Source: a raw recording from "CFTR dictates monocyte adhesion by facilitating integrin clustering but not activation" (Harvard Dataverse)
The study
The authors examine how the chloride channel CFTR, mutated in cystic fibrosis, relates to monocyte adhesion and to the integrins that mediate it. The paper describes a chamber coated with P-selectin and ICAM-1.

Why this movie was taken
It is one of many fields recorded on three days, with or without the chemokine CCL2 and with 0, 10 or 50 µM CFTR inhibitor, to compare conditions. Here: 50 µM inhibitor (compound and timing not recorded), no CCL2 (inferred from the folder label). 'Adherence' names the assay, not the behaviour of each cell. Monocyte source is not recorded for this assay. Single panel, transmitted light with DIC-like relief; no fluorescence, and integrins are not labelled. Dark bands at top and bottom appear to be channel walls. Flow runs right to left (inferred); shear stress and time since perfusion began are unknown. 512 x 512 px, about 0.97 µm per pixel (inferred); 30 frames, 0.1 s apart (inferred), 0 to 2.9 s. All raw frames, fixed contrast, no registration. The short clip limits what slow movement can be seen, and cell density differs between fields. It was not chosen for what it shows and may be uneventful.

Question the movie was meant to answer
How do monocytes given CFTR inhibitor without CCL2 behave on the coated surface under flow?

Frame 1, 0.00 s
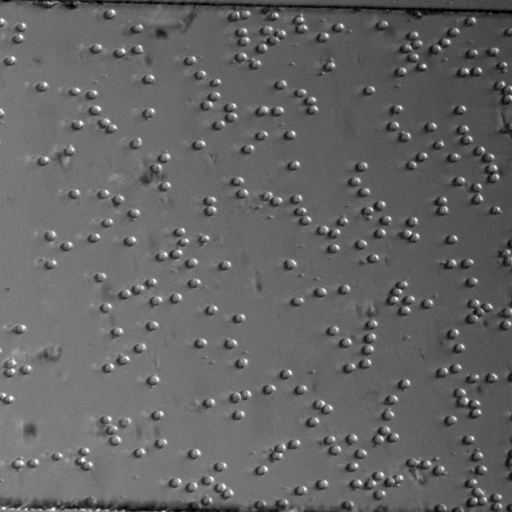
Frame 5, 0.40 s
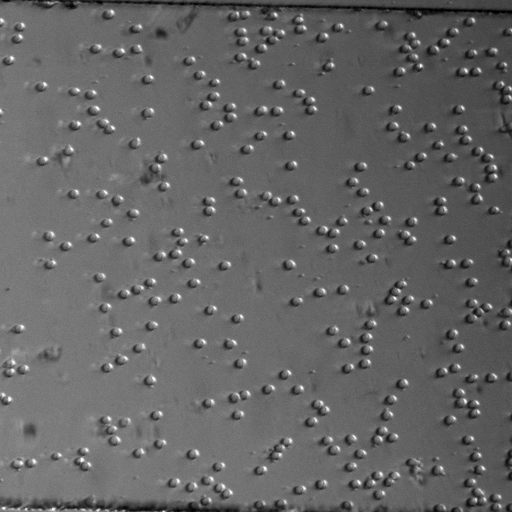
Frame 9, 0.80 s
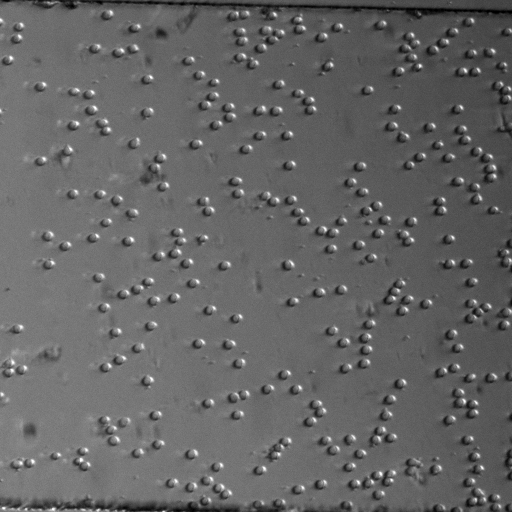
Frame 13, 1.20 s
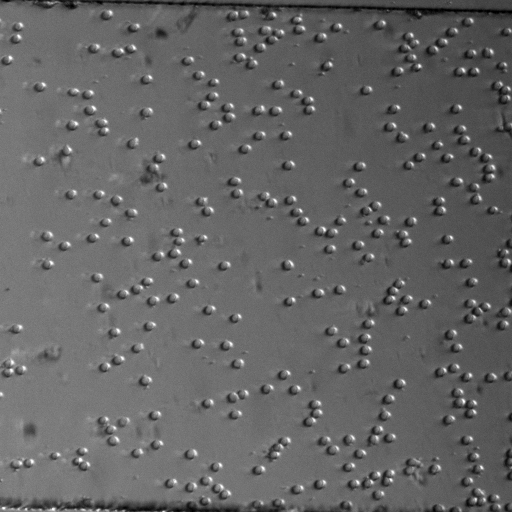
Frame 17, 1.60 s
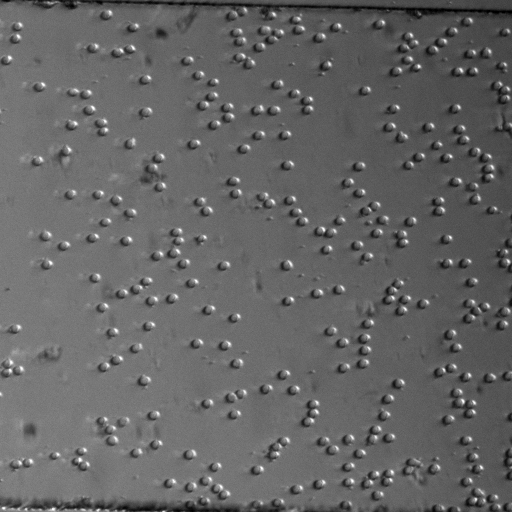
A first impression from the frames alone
A faster monocyte pivots around its slower partner, moving sideways across the flow. The notes describe this pair as sliding past one another, but the close-ups show more. The upstream cell starts nearly behind its partner and shifts about 4 to 5 µm across the flow as it advances. Centre spacing stays near one cell diameter (about 8 µm, read by eye), and the pair ends abreast by about 1.6 s. From then on the two move at nearly the same pace. A lone rolling cell should follow the flow line, so the sideways motion points to contact steering. The two may be adherent (for example L-selectin/PSGL-1 or integrin bonds), or the rear cell may only be deflected around an obstacle. Which of these applies is inference.

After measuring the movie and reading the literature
Some rolling monocytes slide around neighbours they touch
In 29 of 153 touching pairs of rolling monocytes, in fields with and without the inhibitor, the rear cell swung sideways around the front one at nearly constant spacing, which is probably ordinary bumping although sticking between the cells was not tested.

What would decide between bumping and sticking is blockade of cell-cell bonds, and that cannot be done with these recordings. What can be settled is the motion.

A monocyte rolling on a selectin-coated wall normally follows the flow line. In the best-matching pair, the rear cell does not. The two centres stay 8.44 +/- 0.14 px (about 8.2 um) apart while the rear cell swings from 24 to 79 deg off the flow axis by 1.6 s, moving 5.25 px across the flow. None of 137 isolated cells moved more than 2.9 px sideways in that span, and synthetic pairs show that the tracker cannot create the turn. A second pair in the field does the same. The reader's location is imprecise, so the pair was identified by its numbers.

Pivots are a minority event: 29 of 153 rear-contact pairs across six movies, 6 of 24 in this one. They occur in four of five other movies, including 15 of 71 pairs in the two untreated fields, so nothing ties them to the inhibitor. The sparse field had three such pairs and no pivot.

Contact steering is supported with moderate strength. Over 7 frames of approach the sideways push is 0.57 px at contact and 0.03 px at 12-20 px (p=0.017), and stronger over 9 frames. Over 5 frames it is not significant (p=0.17), and without the main movie the 7-frame test gives p=0.13.

The reader left adhesion open, and it remains partly open. After passing abreast, a bonded cell should swing back in. Only 3 of 24 passing pairs were closer to that path than to a straight one, and 16 of 24 drew apart. This argues against lasting bonds as the rule. But departures did not differ from those of non-touching cells (p=0.28), and pair-frames that remained close did drift inward, at about a third of the orbit rate. The main pair itself stopped at abreast and travelled together for 1.3 s, where a hard sphere keeping its speed would have overtaken. Isolated fast cells and non-contact passes slow just as much, so ordinary speed variation suffices. Deflection is about 70% likely, a bond 20%, near-field flow 10%.

Close neighbours are more often abreast than in line, 96 against 51 of 208, but fields disagree and no test links this to pivots.

The source paper could not be opened; its abstract does not mention pair motion. The nearest paper opened concerns tumour cells captured downstream of neutrophils. What is left is a measured, counted, physically ordinary collision between rolling monocytes.

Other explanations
1. Cell-cell bond (L-selectin/PSGL-1 or integrin), about 20% for pair A. For: A stays abreast at 8.2-8.6 px for 1.3 s; all 5 qualifying main-movie contact events slowed relative to the partner after abreast; a steric model with constant free speed predicts A's rear cell about 7.5 px ahead at the end, yet it is 1.6 px behind; contact-conditioned frames show some inward drift. Against: slowing is as large in non-contact passes (median ratio 0.52 against 0.58) and in isolated fast cells (0.71 to 0.38 px/frame); 21 of 24 passing pairs are closer to straight than to orbit. 
2. Near-field hydrodynamic interaction without contact, about 10%. For: a thin film cannot be resolved. Against: no push at 12-20 px.
3. Tracking or drift artefact, under 1%: synthetic calibration, isolated cells.
4. Random sideways wander, under 1% for A: 0 of 137 isolated cells.
5. CFTR-inhibitor effect: not supported, since 15 of 71 rear-contact pairs in the two untreated fields also pivot; dose was not testable.

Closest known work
Nearest opened: PMC3281875 (passages), side-view micro-PIV and CFD of a tumour cell and an adherent neutrophil. Same: contact of two cells under shear, with relative position mattering; it states that moving tumour cells tend to be captured on the downstream side of an adherent neutrophil. Differs: other cell types, fixed partner, flow profiles. Left as new: an in-plane measurement of spacing and angle for two rolling monocytes, with a count.
PMC3110418 (passages): sideways displacement of rolling cells caused by asymmetric P-selectin patterns, not neighbours.
PMC4928115 (passages): neutrophils on P-selectin, tethers and slings; no neighbour collisions in the passages found.
PMC13685610 (passages): later paper that cites the source study as its own earlier work; nothing on pair contact in the passages found.
From memory, not opened: neutrophil strings, L-selectin secondary tethering, hydrodynamic recruitment of rolling cells. These are the 'known kind'; searches for them returned no matching open paper.

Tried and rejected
Speed locking at abreast as a sign of bonding: rejected as a general rule. Orbital return after passing: 3 of 24 pairs only, but contact and non-contact departures do not differ. Approach against departure asymmetry: not established, p=0.07, 0.03 and 0.09 at three contact limits. The approach side of that same set also shows little orbit-like motion (6 of 19). Contact making rear cells faster: main 14.3% of in-line rear windows above 0.6 px/frame against 2.4% isolated, but 0-3% in the other fields. Printed 'lateral change' values in a check used wrong columns and are discarded. A check's p=0.03 is replaced by the fuller a check.

